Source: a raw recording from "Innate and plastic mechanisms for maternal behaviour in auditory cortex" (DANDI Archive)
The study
Virgin female mice can learn to retrieve isolated pups while co-housed with a mother and litter. The authors imaged excitatory or inhibitory neurons in the auditory cortex of female mice while playing pure tones, recorded pup calls, and calls morphed faster or slower, to ask how much sensitivity to pup calls is innate and how experience and oxytocin shape it.

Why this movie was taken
It is a baseline recording from mouse NV54 (C57BL/6), a pup-naive virgin, before co-housing. Pure tones in half-octave steps were played; sound times are not stored, so no brightness change can be tied to a particular tone. In vivo two-photon imaging of a calcium indicator (name not recorded) in excitatory neurons; a cell brightens as calcium rises with firing. One grey panel, 232 frames, about 0.26 s apart, 0 to 59.14 s, cut from raw frames 471-704 of 1450. Running mean of 3 frames (0.8 s), which blurs fast onsets; slight smoothing; fixed contrast, gamma 0.7; enlarged 1.5-fold. Motion and bleaching not corrected. Scale not recorded; the picture may be rotated or mirrored. It may be uneventful.

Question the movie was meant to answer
Do excitatory neurons in a naive female's auditory cortex change in brightness during a session of pure tones, and if so which cells, when, and how alike are they?

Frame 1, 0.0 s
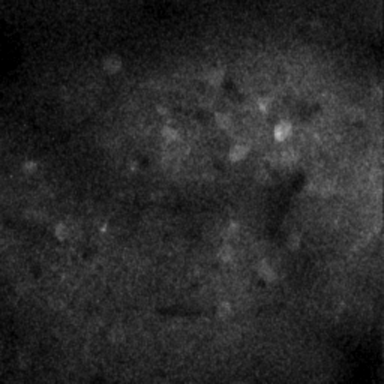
Excitatory neurons of the auditory cortex sit here in a dense mesh of dendrites and axons, the neuropil, in a living virgin mouse that has never cared for pups. Sound reaches such cells through the thalamus and through cortical neighbours. When they spike, voltage-gated channels admit calcium, which binds the indicator and brightens the cell body, and the signal outlasts the spikes because calcium clears and the indicator unbinds slowly. In mouse auditory cortex generally, neighbouring neurons often prefer different frequencies, and local inhibition helps keep responses sparse, so a tone should recruit a scattered few cells. The session asks which cells change and whether they do so together.

At this moment most visible somata are dim, barely above the neuropil glow, which fits low resting calcium. One rounded soma stands out, with a fainter oval neighbour and a small bright cell nearby; a dozen or so weaker somata are scattered elsewhere. The brightest may be firing, or may simply carry more indicator or sit better in focus; only change over time can separate these. The dark elongated gaps are probably blood vessels, which lack indicator and shadow the tissue beneath. Uneven neuropil brightness probably reflects expression and optical depth more than activity.

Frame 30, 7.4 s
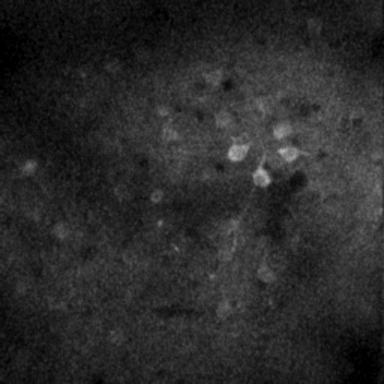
A few excitatory neurons become active in turn, the sparse recruitment expected in this cortex. By 1.3 s the previously dim oval neighbour is about four times brighter, and its proximal dendrites light up, probably because backpropagating spikes open calcium channels there. Its centre, evenly dim beforehand, stays darker than its rim until about 4 s, so the nucleus probably holds indicator that reports the calcium late. A smaller soma above it doubles in brightness as a faint ring at the same time, perhaps through shared input. Both then fade, as slow calcium clearance would produce. A long neurite beside the vessel brightens with them and is gone by 2.6 s; its parent cell is unknown.

A distant soma rises from about 3 s, peaks near 4 s and declines. Two cells near the vessel follow almost together between 6.4 and 7.4 s, each with a process. They probably fired, but the tissue moves at about 6.9 s, so a focus shift may contribute. The initially brightest soma loses nearly half its signal by 7 s, which favours calcium clearing after firing that began before the recording over high expression alone. Shared input or spontaneous firing could drive any of these.

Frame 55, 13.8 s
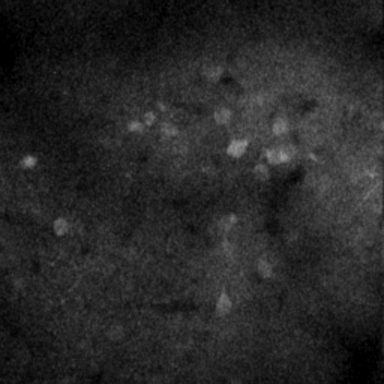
Small groups of scattered excitatory neurons take turns firing. The two vessel-side cells lit at 7.4 s decay at different rates, one mostly by 8.4 s and the other by 10.8 s. The vessel outline barely changes meanwhile, so calcium clearance after spiking now explains them better than a focus shift.

A distant soma brightens by 9.5 s with a thin process. Between about 10.0 and 10.8 s three widely separated cells rise together: the central neuron, which had been fading, a pyramidal-shaped cell with an apical process, and the far lateral soma that fired near 4 s. This tempers the one-after-another picture; shared tone-evoked or state-related input could recruit them, but so could coincidence. The pyramidal-shaped cell peaks about 0.8 s before the other two, which stay high to 11.8 s, suggesting briefer firing.

At 12.8 s another vessel-side soma flares as a ring, lying between the earlier two rather than being either of them. It has lost only part of its signal by 13.8 s, when two small somata have become clearer. The blurrier tissue suggests slight movement, so some of that final dimming may not be neural.

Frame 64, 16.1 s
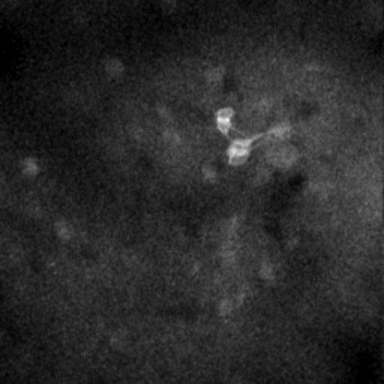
One neuron fires briefly and a neighbouring pair follows. A small soma that was barely visible brightens by 14.3 s, peaks around 14.6 to 14.8 s and is mostly dim by 16.1 s, a short calcium transient that probably reflects a brief burst. As it declines, the soma above the central neuron brightens by 15.4 s as a ring around a darker nucleus. The central neuron follows, rising sharply by 15.9 s along with a thick proximal dendrite, probably through backpropagating spikes as suggested earlier.

The pair's overlap could reflect common thalamic or cortical drive, similar frequency tuning or coincidence. A thin process running between them does not establish a synapse, and nothing here shows that the small soma drove the pair. Meanwhile the cluster of small somata seen at 13.8 s has faded, so activity has not risen across the whole population.

The doubled somata at 16.1 s are tissue motion blended by averaging, so dimming elsewhere in that frame is unreliable. Both neurons had brightened before this, supporting real calcium rises, although a small focus shift may add to them.

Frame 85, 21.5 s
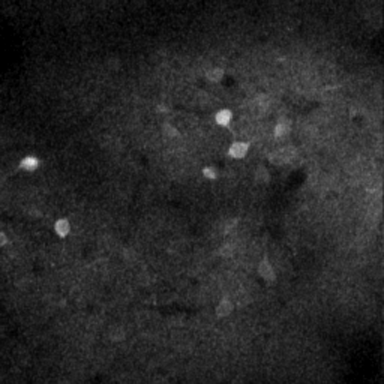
Excitatory firing shifts from the central pair to scattered neurons, each on its own schedule. The upper neuron keeps gaining calcium to about 18 s, then slowly declines; its central partner peaks about a second earlier and lower, so any shared drive affected them unequally. The central neuron's dendrite fades before its soma, as expected where a thin process clears calcium faster. The central soma changes from a ring to a filled disc while dimming. Calcium may be reaching nuclear indicator late, although a small focus shift could look the same; the upper soma nears the display ceiling, so its centre cannot be judged.

The far lateral neuron flashes at 16.9 s, fades, then fires again by 21.2 s, having already fired near 4 and 11 s. Below it, the neuron that lit at 9.5 s rises in two steps, by 18.4 and 20.0 s, and stays high, probably through repeated spiking. The small soma near the central neuron that fired at 14.6 s fires again, peaking at 20.2 s, when a cell at the field's edge also appears. Repeated recruitment on staggered schedules argues against a single population-wide event, but cannot separate different tone preferences from spontaneous firing.

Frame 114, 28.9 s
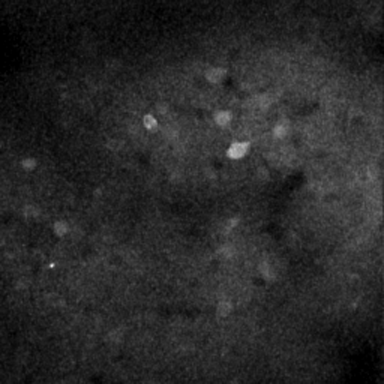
The central neuron fires again, this time without its upper partner, so the pair is not locked to a shared drive. After dimming to 25.1 s, it is far brighter by 25.9 s as a ring around a dark nucleus. A long dendrite lights up toward the lateral neighbour, and a thinner, straight process toward the upper cell, which keeps declining; that process is therefore probably a neurite of the central neuron. The dendrite fades by 28.9 s while the soma fills in. This repeat of the ring-to-disc change, with neighbours in stable focus, favours delayed nuclear calcium over a focus shift.

Earlier, the lower of the two far lateral neurons decays to a dim disc, as calcium clearance predicts. The other dips near 23.8 s, is brighter again by 24.6 s and fades after 26 s; movement at the dip means this may be renewed firing or recovered focus. From 23.0 s a process beside the small soma of 20.2 s brightens, with a swelling at its far end, and is mostly gone by 26.4 s. Short neurite segments elsewhere flash by 25.1 s, probably from cells outside the focal plane. By 28.4 s a small ring-shaped soma fires, one of the two that cleared at 13.8 s, and a point of signal in the neuropil may be a bouton or a neurite in cross-section.

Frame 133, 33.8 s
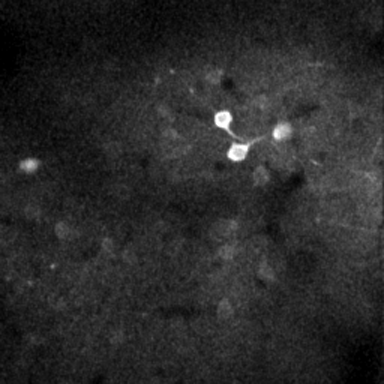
After a quiet stretch, four excitatory neurons begin firing within about 1.5 s. Until 31.2 s, the ring-shaped soma from 28.9 s decays, and a branched neurite at the field's edge lights up and fades, probably a dendrite or axon of an unseen cell. A small soma below the vessel flashes weakly at 31.7 s. The central neuron then fires by 32.3 s, with its dendrite. By 33.0 s its lateral neighbour, the brightest soma at the start, and the far lateral neuron are bright, and by 33.8 s the upper neuron joins, as a ring around its dark nucleus. The soma below the far lateral neuron stays dim, so recruitment remains selective.

The upper neuron followed the central one here but led it near 15.4 s, which argues against a fixed relay. Shared thalamic or cortical drive with variable timing could explain both, as could coincidence. A curved link brightens with the upper neuron and arches over the central soma, whereas the straight process at 26 s ran directly into that soma. The curved link is therefore probably the upper cell's dendrite, separate from the central cell's own neurite.

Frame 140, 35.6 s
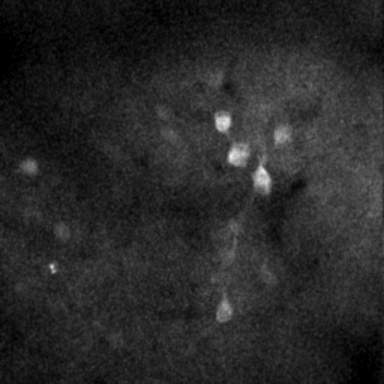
Two more excitatory neurons join the sequence as the earlier four begin to recover. The vessel-side neuron that fired at 7.4 s starts rising by 34.1 s and is bright by 34.8 s, with its main dendrite and finer processes. The pyramidal-shaped neuron follows, faint at 34.3 s and a clear ring with processes at both ends by 34.8 s. Backpropagating spikes probably carry calcium entry into the dendrites of both. A thin neurite runs between them. It was also visible when the vessel-side cell fired at 7.4 s but not when the pyramidal-shaped cell fired at 10.8 s, so it probably belongs to the vessel-side cell; it shows no synapse. Their near-coincidence fits shared drive arriving later than for the first group, or chance.

Meanwhile the lateral neighbour and far lateral neuron decline, while the upper and central neurons stay bright and change from rings to discs by 35.1 s. That change precedes most of the blurring, which supports delayed nuclear calcium. A bright point among the distant cells, probably a bouton or a neurite in cross-section, also intensifies by 34.8 s. From 35.3 s movement doubles it and the somata, so the apparent dimming after that may not be calcium clearance.

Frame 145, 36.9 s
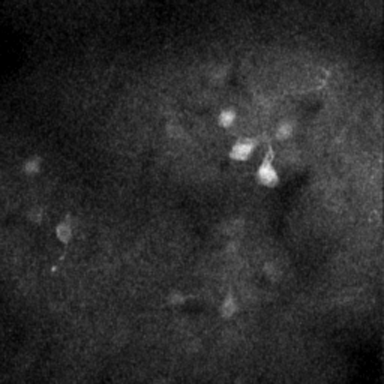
Firing probably continues in the central and vessel-side neurons while several new elements join, extending the recruitment that began near 32 s. By 36.1 to 36.4 s the vessel-side soma is brighter with a sharp dendrite, and the central neuron's dendrite is visible again, reaching toward its lateral neighbour. Renewed backpropagating spikes would explain both, although recovered focus after the movement may add to them. The paired dendrites at 36.6 s are one process doubled by motion. The pyramidal-shaped neuron fades, as calcium clearance predicts.

Among the distant cells, a dim soma climbs steadily from 36.1 s to a ring with a thin process by 36.9 s. That process runs to the bright point, so the point may be part of this neuron rather than an unrelated bouton. It was bright well before the soma, however, and now dims as the soma rises, so a crossing neurite remains possible. A long neurite beyond the upper neuron also brightens between 36.1 and 36.6 s; its parent is unseen. A small soma near the pyramidal-shaped cell emerges by 36.4 s.

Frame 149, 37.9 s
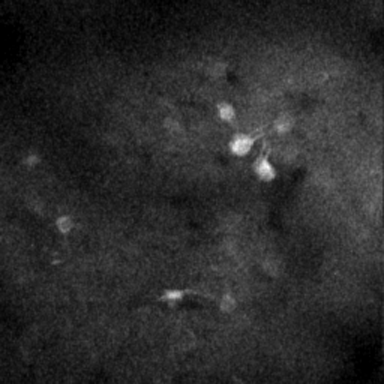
A newly recruited excitatory neuron fires while some of the earlier activity recedes. The small soma near the pyramidal-shaped cell, dim at 36.9 s, brightens steadily to 37.6 s and stays bright at 37.9 s, and thin processes light up at both ends. Calcium entry during a spike burst, carried into the neurites by backpropagation, probably explains this. Tissue movement may add to it, but neighbouring cells do not brighten with it. One process skirts a dark gap, probably a vessel, toward the pyramidal-shaped cell, which continues to dim, so this is not a shared rise.

The central neuron stays bright and its dendrite becomes clear by 37.4 s, consistent with continued spiking or better focus; its later pairing, like the vessel-side cell's, is probably motion doubling. The distant ring-shaped neuron holds its calcium as the nearby point and thin process fade, leaving their connection unsettled. The long neurite beyond the upper neuron also fades, probably through calcium clearance.

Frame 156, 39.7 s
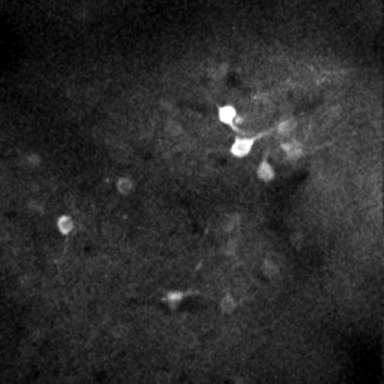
Excitatory neurons fire in another selective cluster, the second in under ten seconds to include the central pair. The upper neuron, much dimmer until 38.4 s, brightens by 38.9 s and is intensely bright by 39.4 s. The central neuron brightens again, with a bright rim and thick dendrite, as expected when new calcium enters the cytoplasm before reaching nuclear indicator. Returning focus as movement settles may sharpen both, but the vessel-side neuron declines throughout, and the small soma near the pyramidal-shaped cell peaks near 38.7 s and then declines, so focus alone cannot explain the rise.

The curved link lights with the upper neuron again, supporting its being that cell's dendrite. A small knob beside the soma brightens by 38.7 s, before the soma's main rise, and loses half its signal soon after 39.2 s while the soma stays bright, so it is probably a separate element.

A branched neurite of an unseen cell flashes from 38.9 to 39.4 s. A mid-field ring-shaped soma appears, and a soma beside the vessel-side cell follows by 39.4 to 39.7 s. The distant ring-shaped neuron also rises, and its thin process returns without the bright point, suggesting that the process is its own and the point is separate.

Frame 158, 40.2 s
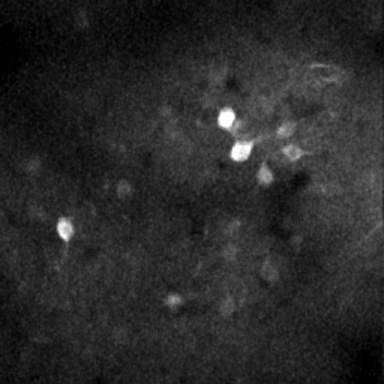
Excitatory neurons keep the calcium from their recent burst, while a movement of the tissue changes which parts of them lie in focus. The upper and central neurons stay intensely bright. The central soma's darker interior fills in and its dendrite and the curved link fade, as they would if calcium cleared from thin processes while reaching nuclear indicator. Here, though, the whole field shifts together and the 39.9 s frame doubles the distant ring-shaped neuron, so a new focal plane could produce the same picture.

That distant neuron is brighter and fuller by 40.2 s, with its process still attached. It was already rising, so continued spiking is plausible. The soma beside the vessel-side cell sharpens into a ring with a process without clearly brightening, which suggests better focus rather than new firing. Looping neurites beyond the upper neuron and one at the field's edge appear with the shift, while the mid-field soma dims and the small soma near the pyramidal-shaped cell loses its processes. None of these is safe evidence of activity.

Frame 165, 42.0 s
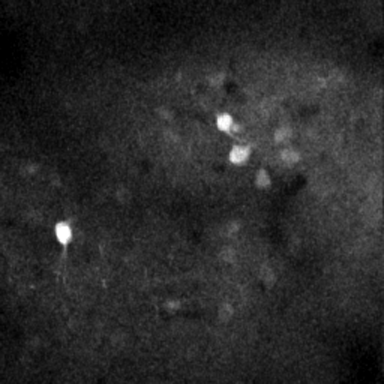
The distant ring-shaped neuron keeps accumulating calcium as the central neuron begins to recover, so these cells remain on separate schedules. Its soma is brighter by 40.5 to 41.0 s, with processes at both ends, and by 42.0 s its dark centre has filled. Continued spiking with calcium reaching nuclear indicator late would explain this, although the tissue moves again around 41.5 s and the soma now nears the display ceiling, which could hide a dark centre.

The curved link and the central dendrite return sharply from 40.5 to 41.0 s while both somata stay bright, so their fading at 40.2 s was probably a focus effect rather than calcium clearance. The link now runs smoothly into the process toward the lateral neighbour, so the upper neuron may own part of what I assigned to the central cell, or the two dendrites may cross.

The central soma has lost about a quarter of its signal by 42.0 s, probably from slow calcium clearance, while the upper one is almost unchanged, so the pair recovers at different rates. The soma beside the vessel-side cell loses its ring and process, and neurite fragments appear near the distant neuron; focus could explain both.

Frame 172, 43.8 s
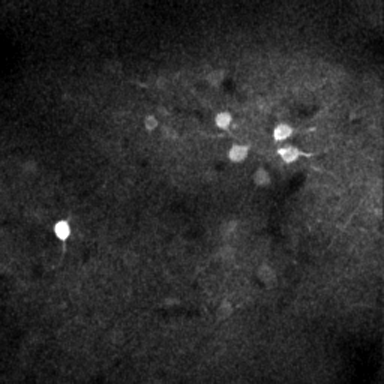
Two adjacent excitatory neurons lateral to the central pair fire almost together as the pair recovers. The upper one is the lateral neighbour that fired with the central pair at 33 s; the lower one fired near 7 s and weakly at 39.7 s, so partners have changed. The lower cell sprouts a faint dendritic signal by 43.3 s. By 43.5 s both somata are rising, and by 43.8 s both are bright with darker centres, as expected when fresh calcium fills the cytoplasm before reaching nuclear indicator. The lower cell's tapering dendrite lights too, probably through backpropagating spikes. The upper and central neurons dim over the same second, so refocusing alone cannot explain the rise. Shared input could recruit the two neighbours, as could coincidence. The small ring-shaped soma of 28.9 s also fires again by 43.5 s, and thin neurites of unknown origin emerge beyond the lateral cells.

The curved link, clear until 42.5 s, fades before the central somata do, consistent with faster clearance from thin processes, although focus may contribute. The distant neuron stays very bright while its forked process fades; its soma is too close to the display ceiling to show whether it is still spiking.

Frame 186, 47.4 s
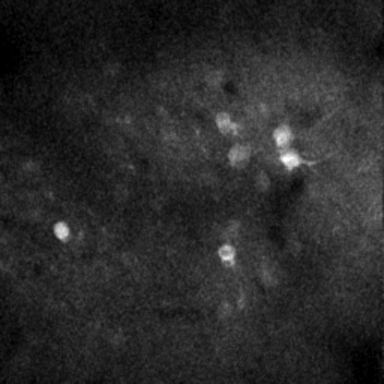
The two lateral neighbours keep accumulating calcium, then decline slowly while a new neuron fires elsewhere. Both brighten further by 44.3 s and their darker centres fill, the same ring-to-disc sequence as in the central pair, again fitting late calcium arrival at nuclear indicator, although both reach the display ceiling. The upper one loses only about a tenth by 46.9 s; the lower one loses about a fifth by 46.1 s and then holds. The lower cell halved in about a second after 7 s, so this slow decline suggests continued spiking. The central pair meanwhile keeps declining, so the two pairs are out of step. The small knob beside the upper neuron returns by 45.1 s while that soma fades, so it may belong to another cell.

A curved neurite at the field's edge, its parent unseen, flashes from 45.6 s, peaks near 46.1 s and is gone by 47.4 s. The soma that flashed weakly at 31.7 s, barely visible at 46.1 s, is a bright ring with a process by 46.9 s, probably after a fresh spike burst. The distant neuron finally dims and the small ring-shaped soma fades, consistent with calcium clearance, but movement blurs 47.4 s, so the last drop, including the upper lateral cell's, is uncertain.

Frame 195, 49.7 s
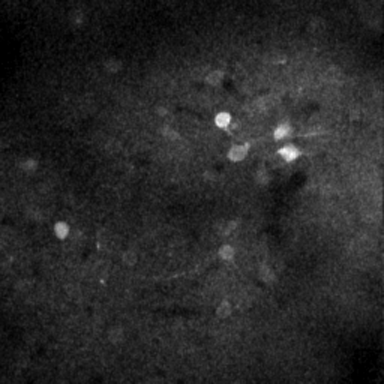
The upper neuron of the central pair fires again, this time without its central partner, so each cell of the pair can be active alone. Its soma is a bright ring by 47.6 s, intense by 48.6 s and nearly filled by 49.7 s, while the central soma stays dim. The curved link lights with it and by 48.6 to 48.9 s extends past the dim central cell toward the lateral neighbours. The upper neuron therefore probably owns the link and a process toward those cells; a similar process lit when the central cell fired alone near 26 s, so the two dendrites may run side by side. The adjacent knob now looks like a small, separate rounded soma.

The lower lateral cell fires again at the same time: by 47.6 s it is about a third brighter than before the movement, while its upper neighbour keeps declining, so shared drive now pairs it with a different cell, unless by chance. It stays high with its dendrite until 49.2 s, then fades by 49.7 s, as calcium clearance would produce, but a neurite beyond its upper neighbour appears meanwhile, so focus may contribute. The soma that fired near 46.9 s loses its ring and dims, suggesting a brief burst. A long, thin neurite near it emerges from 48.9 s, probably another cell's, since that soma is declining.

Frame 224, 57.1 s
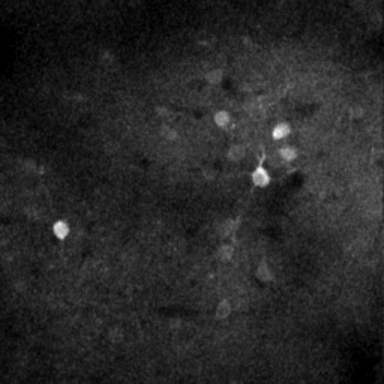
The two lateral neighbours fire again, but staggered this time, so their near-simultaneous rise at 43.8 s does not reflect a fixed coupling. Both fade to 52.2 s. The lower cell is then intensely bright by 53.3 s, with a tapering dendrite, while the upper one stays dim until it brightens by 54.5 s. The lower cell decays first. Variable shared drive or separate inputs could explain this.

The distant neuron fires afresh by 50.9 s, regaining its ring and process, falls partway and rises again at about 55.3 s, so repeated firing rather than one long transient keeps it bright. The upper neuron of the central pair brightens slightly, then declines slowly as calcium clears. The rounded body beside it flares at 53.3 s without it, supporting a separate cell.

The vessel-side neuron, which had decayed since its 36 s peak, rises from 56 s to a bright ring by 57.1 s, with a forked dendrite and the same thin opposite process seen at 7.4 and 34.8 s, probably after a spike burst with backpropagation. A branched neurite of unseen origin is visible from about 50.2 to 51.4 s, and a small distant soma brightens briefly, peaking near 52.4 s.

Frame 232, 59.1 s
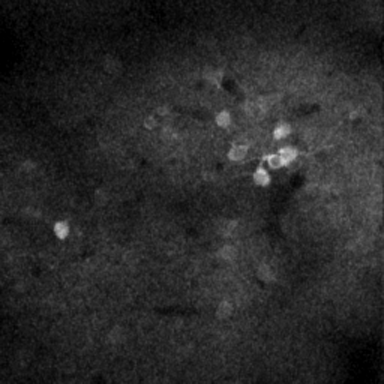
The recording ends with another local cluster of firing. The central neuron, dim at 57.3 s, becomes a faint ring by 58.1 s and a clear one by 58.9 s, a small rise, while its upper partner stays dim, again showing they can fire separately. The lower lateral neuron rises again over the same second, with a long neurite pointing away from the cluster. A small soma pressed against it is faint at 58.4 s and a bright ring by 58.9 s; it lies where the vessel-side soma flared at 12.8 s, so it is probably that cell firing for a second time. Shared input could recruit all three, as could coincidence. The tissue also moves, and two small distant rings sharpen near the end, so focus may contribute, but the upper lateral neuron dims meanwhile.

The vessel-side neuron with the forked dendrite fills and dims, fitting calcium clearance and late nuclear calcium. A process from the small soma meets that dendrite, leaving ownership and any contact uncertain.

Over the minute, scattered cells fired repeatedly in shifting combinations, never as one population; whether tones drove them remains unknown.

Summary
Excitatory neurons in this naive female's auditory cortex signal through calcium: spikes admit it, the indicator brightens, and slow clearance leaves a tail of seconds. At 0 s most somata were dim; the brightest, the upper lateral cell, was already decaying. Scattered cells then fired in small, shifting groups. The central neuron fired at 1.3 s, and again with its upper partner near 15.4 to 15.9 s. Four cells began to rise between about 31.8 and 33.3 s, followed by the vessel-side and pyramidal-shaped cells at 34.8 s. Two lateral neighbours rose together at 43.8 s but staggered at 53.3 to 54.5 s. A last local cluster formed at 58 to 59 s. Lit dendrites probably reflect backpropagating spikes.

Most cells fired more than once: the far lateral neuron near 4, 11, 17, 21 and 33 s, the vessel-side neuron near 7, 36 and 57 s, and the distant neuron from 9.5 s onward.

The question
Partly answered. Excitatory neurons clearly change brightness: against 0 s, different sets are bright at 21.5, 37.9, 43.8 and 59.1 s. The central, upper, lateral, vessel-side, far lateral and distant neurons account for most of the large events, while many other somata stay dim. The cells resemble each other in form, with rises within about a second, half-decays of roughly 1 to 3 s after most isolated events and often ring-then-disc filling, but differ in timing, size and duration. No population-wide event occurred: at most six of fourteen tracked cells were above half their range at once, near 48 s. Tissue movement, largest near 24, 36 to 40, 48 and 58 s, makes small changes unreliable, and averaging limits onset order. Without sound times, the movie cannot show whether tones drove any event, or any cell's frequency preference. The same main cells also fire in shifting groups in a recording of this field during pup calls, so such activity is not by itself a sign of tones.

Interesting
1. Several somata, including the central, pyramidal-shaped and distant cells, brighten as rings and then fill; the central neuron's centre goes from 0.6 of its rim at 1.3 s to equal by about 4 s. Calcium may reach nuclear indicator late, which could matter for activity-dependent transcription. Sure of the change, unsure of the cause: cultured hippocampal neurons showed no measurable lag across the nuclear envelope [PMC1950097], so slower nuclear indicator or focus shifts are alternatives, and indicator can build up in nuclei with long expression [PMC9699699]. Test with a nucleus-restricted indicator beside a cytosolic one, and volumetric imaging.

2. Neighbours fire together in one episode and apart in the next, and the order within the central pair reverses. At 47.6 s the upper central and lower lateral cells rise together without their earlier partners. This could reflect variable shared input or partly overlapping tuning. Sure of the changing partners, unsure of the cause. Test with recorded tone times, trial-by-trial noise correlations, silent periods and paired recordings.

3. The distant neuron rises from about 36 s, nears the display ceiling by 42 s, rises again at 51 and 55 s and is still bright at 59.1 s. Its transient at 9.5 s halved in about 2 s, and in the pup-call recording it also stays bright for over ten seconds and then recovers, so repeated spiking fits better than slow clearance or poor health. Moderate confidence. Test with targeted electrophysiology during imaging, and a measure of indicator level.

